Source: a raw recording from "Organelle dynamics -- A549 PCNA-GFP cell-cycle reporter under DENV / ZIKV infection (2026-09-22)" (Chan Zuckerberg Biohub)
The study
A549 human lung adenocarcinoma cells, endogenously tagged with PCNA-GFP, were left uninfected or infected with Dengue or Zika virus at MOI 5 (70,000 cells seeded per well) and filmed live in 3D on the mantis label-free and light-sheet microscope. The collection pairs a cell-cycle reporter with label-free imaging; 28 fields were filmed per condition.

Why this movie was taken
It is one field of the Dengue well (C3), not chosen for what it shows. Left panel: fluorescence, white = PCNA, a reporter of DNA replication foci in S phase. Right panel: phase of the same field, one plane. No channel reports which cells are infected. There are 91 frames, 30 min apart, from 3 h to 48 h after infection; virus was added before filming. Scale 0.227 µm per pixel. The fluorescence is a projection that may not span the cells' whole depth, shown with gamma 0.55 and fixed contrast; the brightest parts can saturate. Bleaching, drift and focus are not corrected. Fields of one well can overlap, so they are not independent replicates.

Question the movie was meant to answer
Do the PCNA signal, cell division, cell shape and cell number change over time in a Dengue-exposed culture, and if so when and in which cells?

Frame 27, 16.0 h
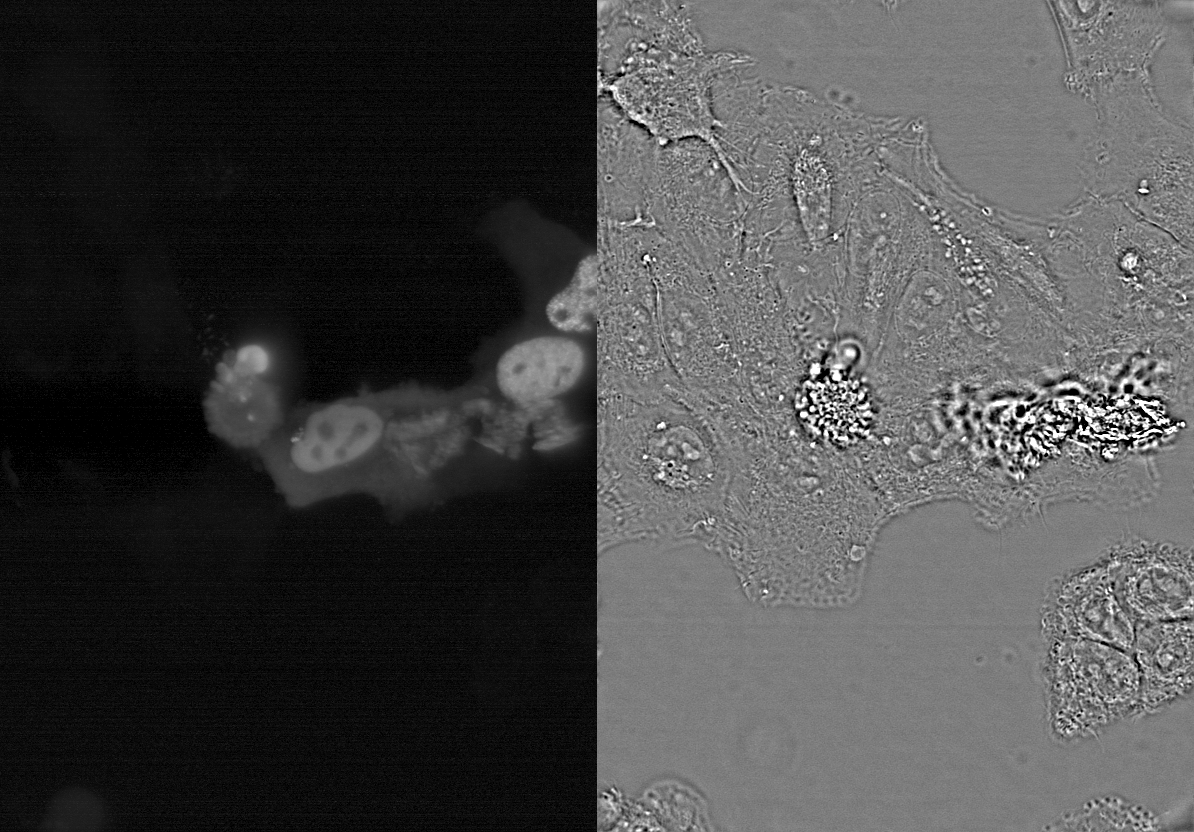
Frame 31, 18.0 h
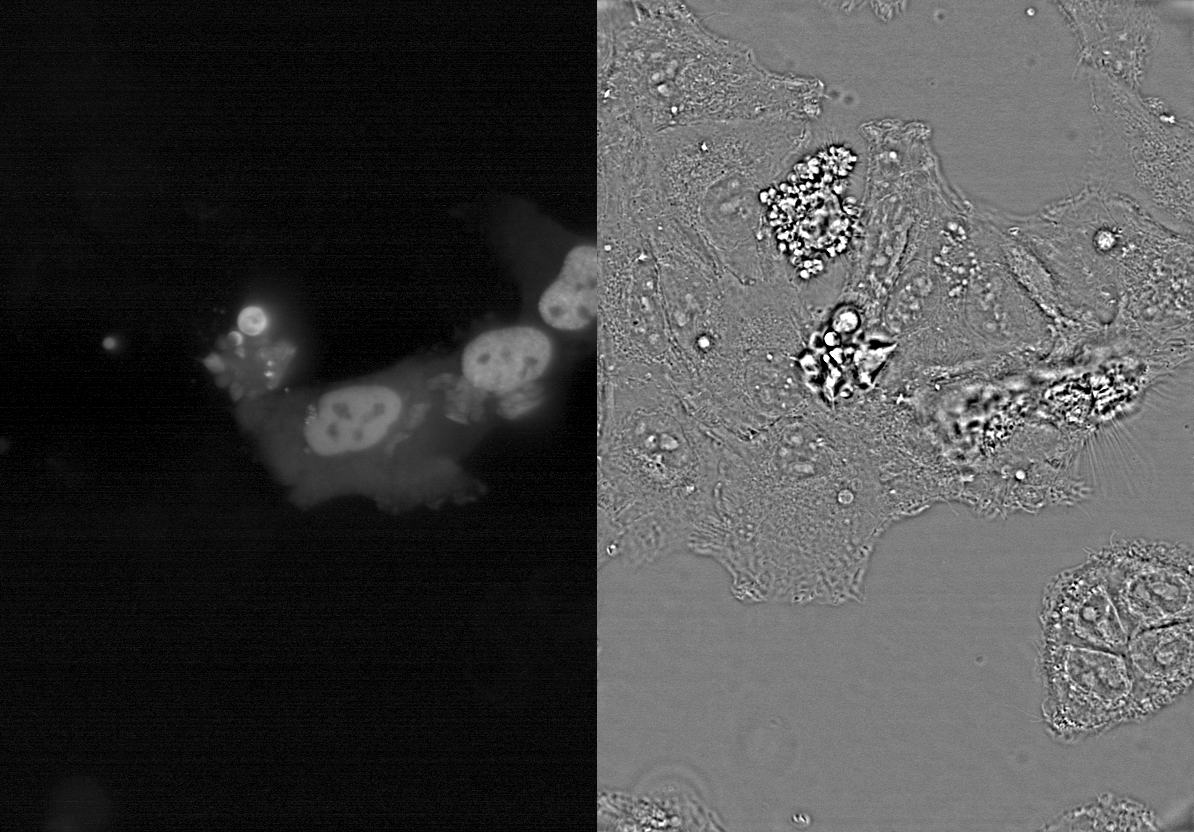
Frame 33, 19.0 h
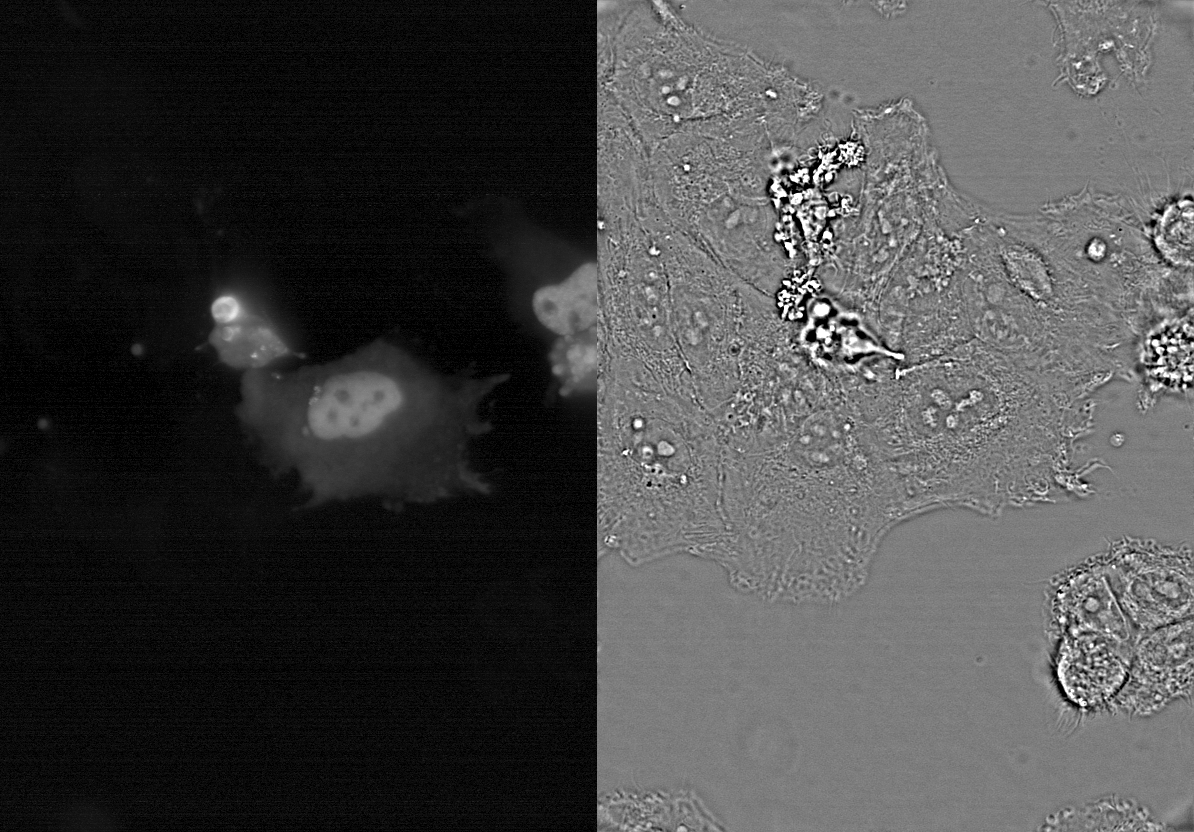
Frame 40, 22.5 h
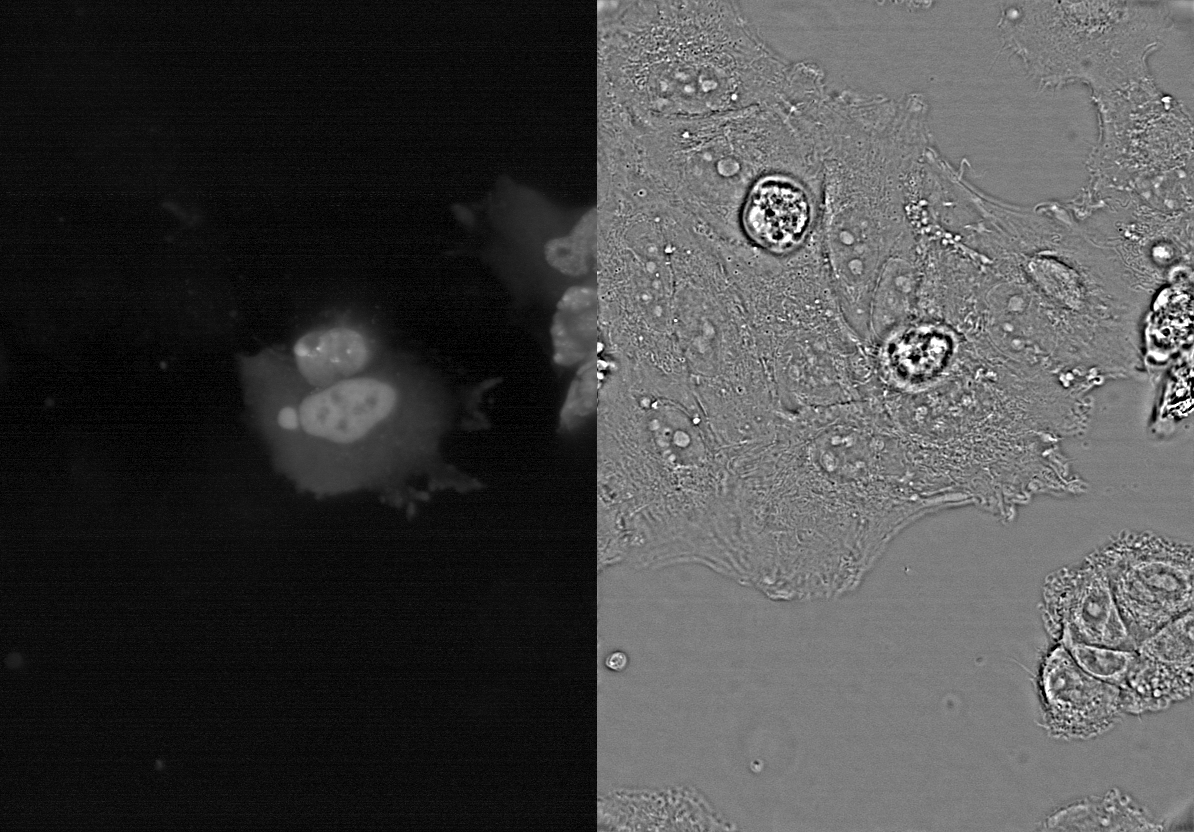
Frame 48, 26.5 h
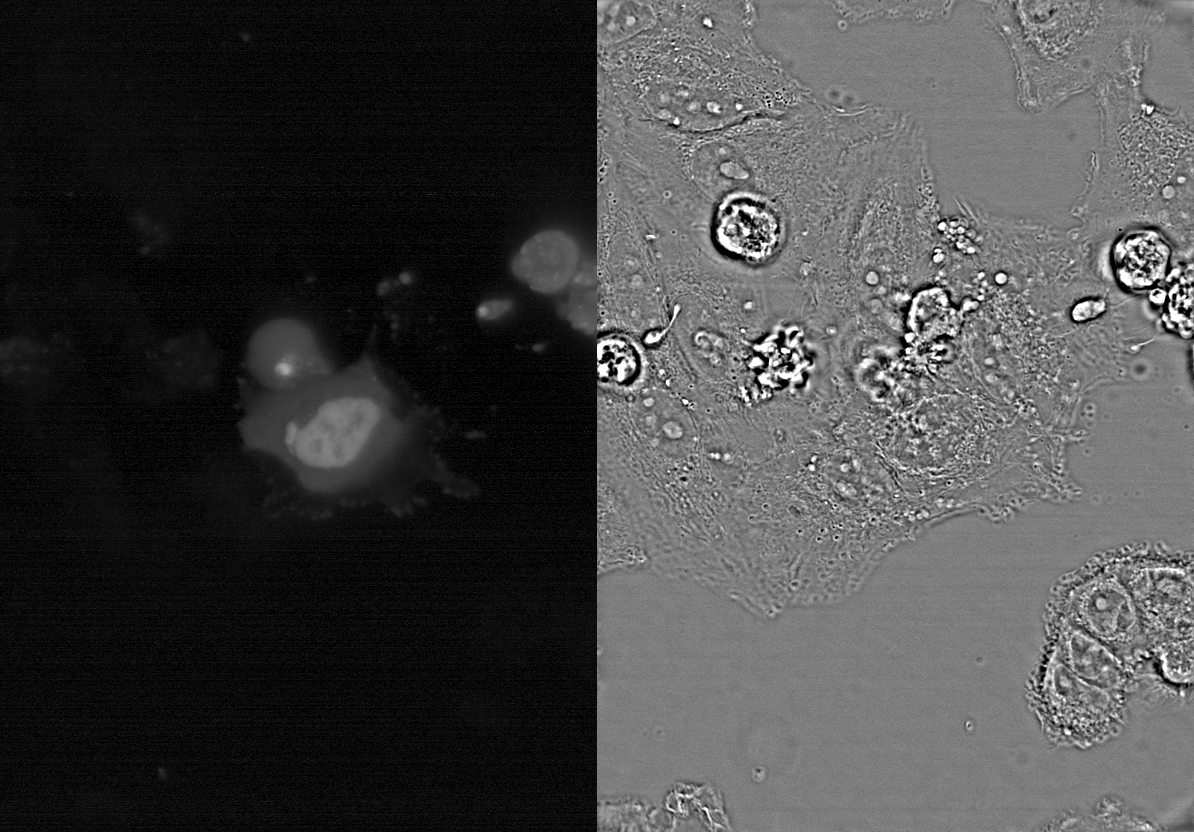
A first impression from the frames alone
Nuclear PCNA falls and cytoplasmic PCNA rises hours before a flat cell collapses. Seen: between 19.5 and 21 h the nucleus dims and turns granular while the cytoplasm brightens; the outline persists and the cell stays spread until about 24.5 h. The first pair's survivor holds its level, against bleaching. Known: flavivirus proteases are reported to attack nuclear pore proteins, and nuclear envelope rupture also releases nuclear protein. Inference: loss of nuclear compartmentation may come before death and could be a live readout of viral pore damage or of early caspase action.

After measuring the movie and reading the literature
One cell leaked nuclear PCNA before dying
In a dengue-exposed culture, 1 of 11 dying lung cancer cells shifted PCNA from its nucleus to its cytoplasm over about two hours while still flat, partly regained the contrast, and collapsed about three and a half hours later; the cause is untested.

What could not be tested comes first: infection, envelope rupture, caspase activity and total PCNA in this cell are unread; no dying uninfected cell was followed; and the test for repetition came out against a general claim, with 1 of 11 dying cells showing the event.

That one event is seen clearly. In a flat A549 cell at the right edge of this Dengue field, with gamma undone and background subtracted, the same nuclear lobe falls from 258 at 19.0 h to 137 at 21.0 h while cytoplasm rises from 18 to 31; the ratio drops from 14 to 4.4 (another segmentation agrees). The cell stays spread, keeps its nucleoli and does not divide. Opposite signs exclude bleaching and simple defocus. A projection that does not span the cell, or a flattening nucleus, could give part of the dimming, but not easily the cytoplasmic rise far from the nucleus.

Two details change the reading. The nucleus was dimming from 17 h as its replication texture faded, so only the later part is redistribution. And the ratio partly recovers, to 7.9 by 24.0 h, before retraction at 24.5 h. Most of that is cytoplasmic dimming, so resealing is possible but not shown.

Ten other dying cells, six... in all from three Dengue fields and one Zika field, were followed towards collapse. Nine usable ones lack the abrupt paired change. The tenth, the dead sister, shows a falling ratio that debris makes unusable. One Dengue cell did the reverse; one turned granular and 11% dimmer without a cytoplasmic rise; one showed a slow earlier slide. Of 17 other automatic hits, 11 viewed were mitoses, dead bodies or tracking errors and 6 were not viewed.

The best explanation, inferred, is a temporary envelope leak in a stressed cell. The nearest paper opened, a review (PMC7184752), describes transient ruptures releasing nuclear proteins before apoptotic morphology, and leak through caspase-cut pores. No bubble is seen here. The dead sister pressing on the nucleus is a mechanical alternative; cell-cycle loss of PCNA explains the early decline only.

Viral pore damage is possible, since Dengue and Zika proteases degrade nucleoporins in Huh-7 cells, but nothing here favours it. What is left as new is one example with endogenous PCNA in a Dengue-exposed well; searches of open papers found no such live report, and the record has no paper. Minute-scale imaging with an NLS reporter, a rupture marker and viral antigen, including dying uninfected cells, would decide it.

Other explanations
1. Mechanical rupture or stress from the dead sister: it died at 18.5 h and its rounded body then lies against this two-lobed nucleus. Timing fits; contact proves nothing. About 0.15, within the envelope group.
2. Early caspase pore cleavage: plausible from the literature; partial recovery and 3.5 h of flat survival argue against irreversible demolition. About 0.12, same group.
3. Dengue protease cleavage of nucleoporins: reported in Huh-7 cells; infection is unread here, and 0 of 5 other dying Dengue-well cells in which it could be judged shift. About 0.05, same group.
4. Cell-cycle relocation or loss after S phase: the early decline follows loss of S-phase texture. Cytoplasm rising about 70% within 1 h without division was not seen in the control hits inspected, but 5 of 11 control hits were not cropped. About 0.2.
5. Geometry or projection (flattened nucleus, thicker lamella, depth not spanned): the summed-signal fall with stable area and the rise far from the nucleus argue against it as the whole cause, without excluding a share. About 0.2.
6. Light from the dying neighbour: the rise fills the sharp outline of the lamella away from it. About 0.03.
7. Bleaching or defocus alone: excluded by the opposite signs.

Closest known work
Nearest opened: PMC7184752, review on the nuclear envelope in apoptosis. Same: nuclear proteins leave for the cytosol transiently and before apoptotic morphology, through Bax-dependent bubbles and ruptures; caspase-cut pores also leak. Differs: other triggers and reporters, visible bubbles; the passages read do not treat flavivirus or PCNA. Left as new: one example with endogenous PCNA in a Dengue-exposed well.
PMC7354628 (opened at passages): Dengue and Zika NS2B3 cleave nucleoporins in Huh-7 cells, tested at 12, 24, 48 h. Same: virus family, pore target. Differs: fixed cells and blots in the passages read, no live leakage or PCNA.
PMC4962089 (abstract only): live transient nuclear ruptures in lamin A/C-deficient cells. Same: transient mixing. Differs: no virus.
PMC9168989 (abstract only): SARS-CoV-2 M protein and infection reallocate PCNA. Differs: another virus; immunofluorescence and fractionation.
PMC10476967 (abstract only): caspases trim or demolish pores. Same: candidate mechanism. Differs: differentiation and ER stress.

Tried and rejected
Automatic search for nuclear fall with cytoplasmic rise within 2 h, six movies: 18 hits. One is the index cell (frames 31-35). Eleven others were cropped and were mitoses, rounded or dead bodies, or edge and debris errors. Six were not cropped (five control, one Dengue), so absence in controls is not established.
Pre-death course in other cells. Main: upper sister N/C 3.6-4.3 then 4.1; survivor about 3.0-3.6, N falling slowly 249 to 192; lower sister N about 265-323 but N/C reads 7.9 to 3.8 in its last three frames - taken at face value this resembles a leak, but the ring lies in bright debris, so it is unusable, not negative. Field 0020: top cell 9.2 to 8.6, nucleus granular and 11% dimmer in its last flat frames without cytoplasmic rise (a possible weak relative); triangular cell 3.8-4.1 in its last six frames, after a slow earlier slide from 5.2 with cytoplasm 68 to 88 over some 3 h. Field 0216 dying sister: N 159 to 171, cytoplasm 27 to 18, the reverse of leakage; the a check trace so labelled followed the wrong sister and is discarded. Zika: lower-right N 248 to 185 with cytoplasm also falling (N/C 4.6-5.7); centre 5.3-6.0; right crescent N/C rises 10 to 15; top N falls 339 to 224 with cytoplasm also falling.
Rejected: a general live readout of coming death at 30 min sampling. Discarded: summed nuclear signal after frame 36, where mask and frame edge cut the nucleus.

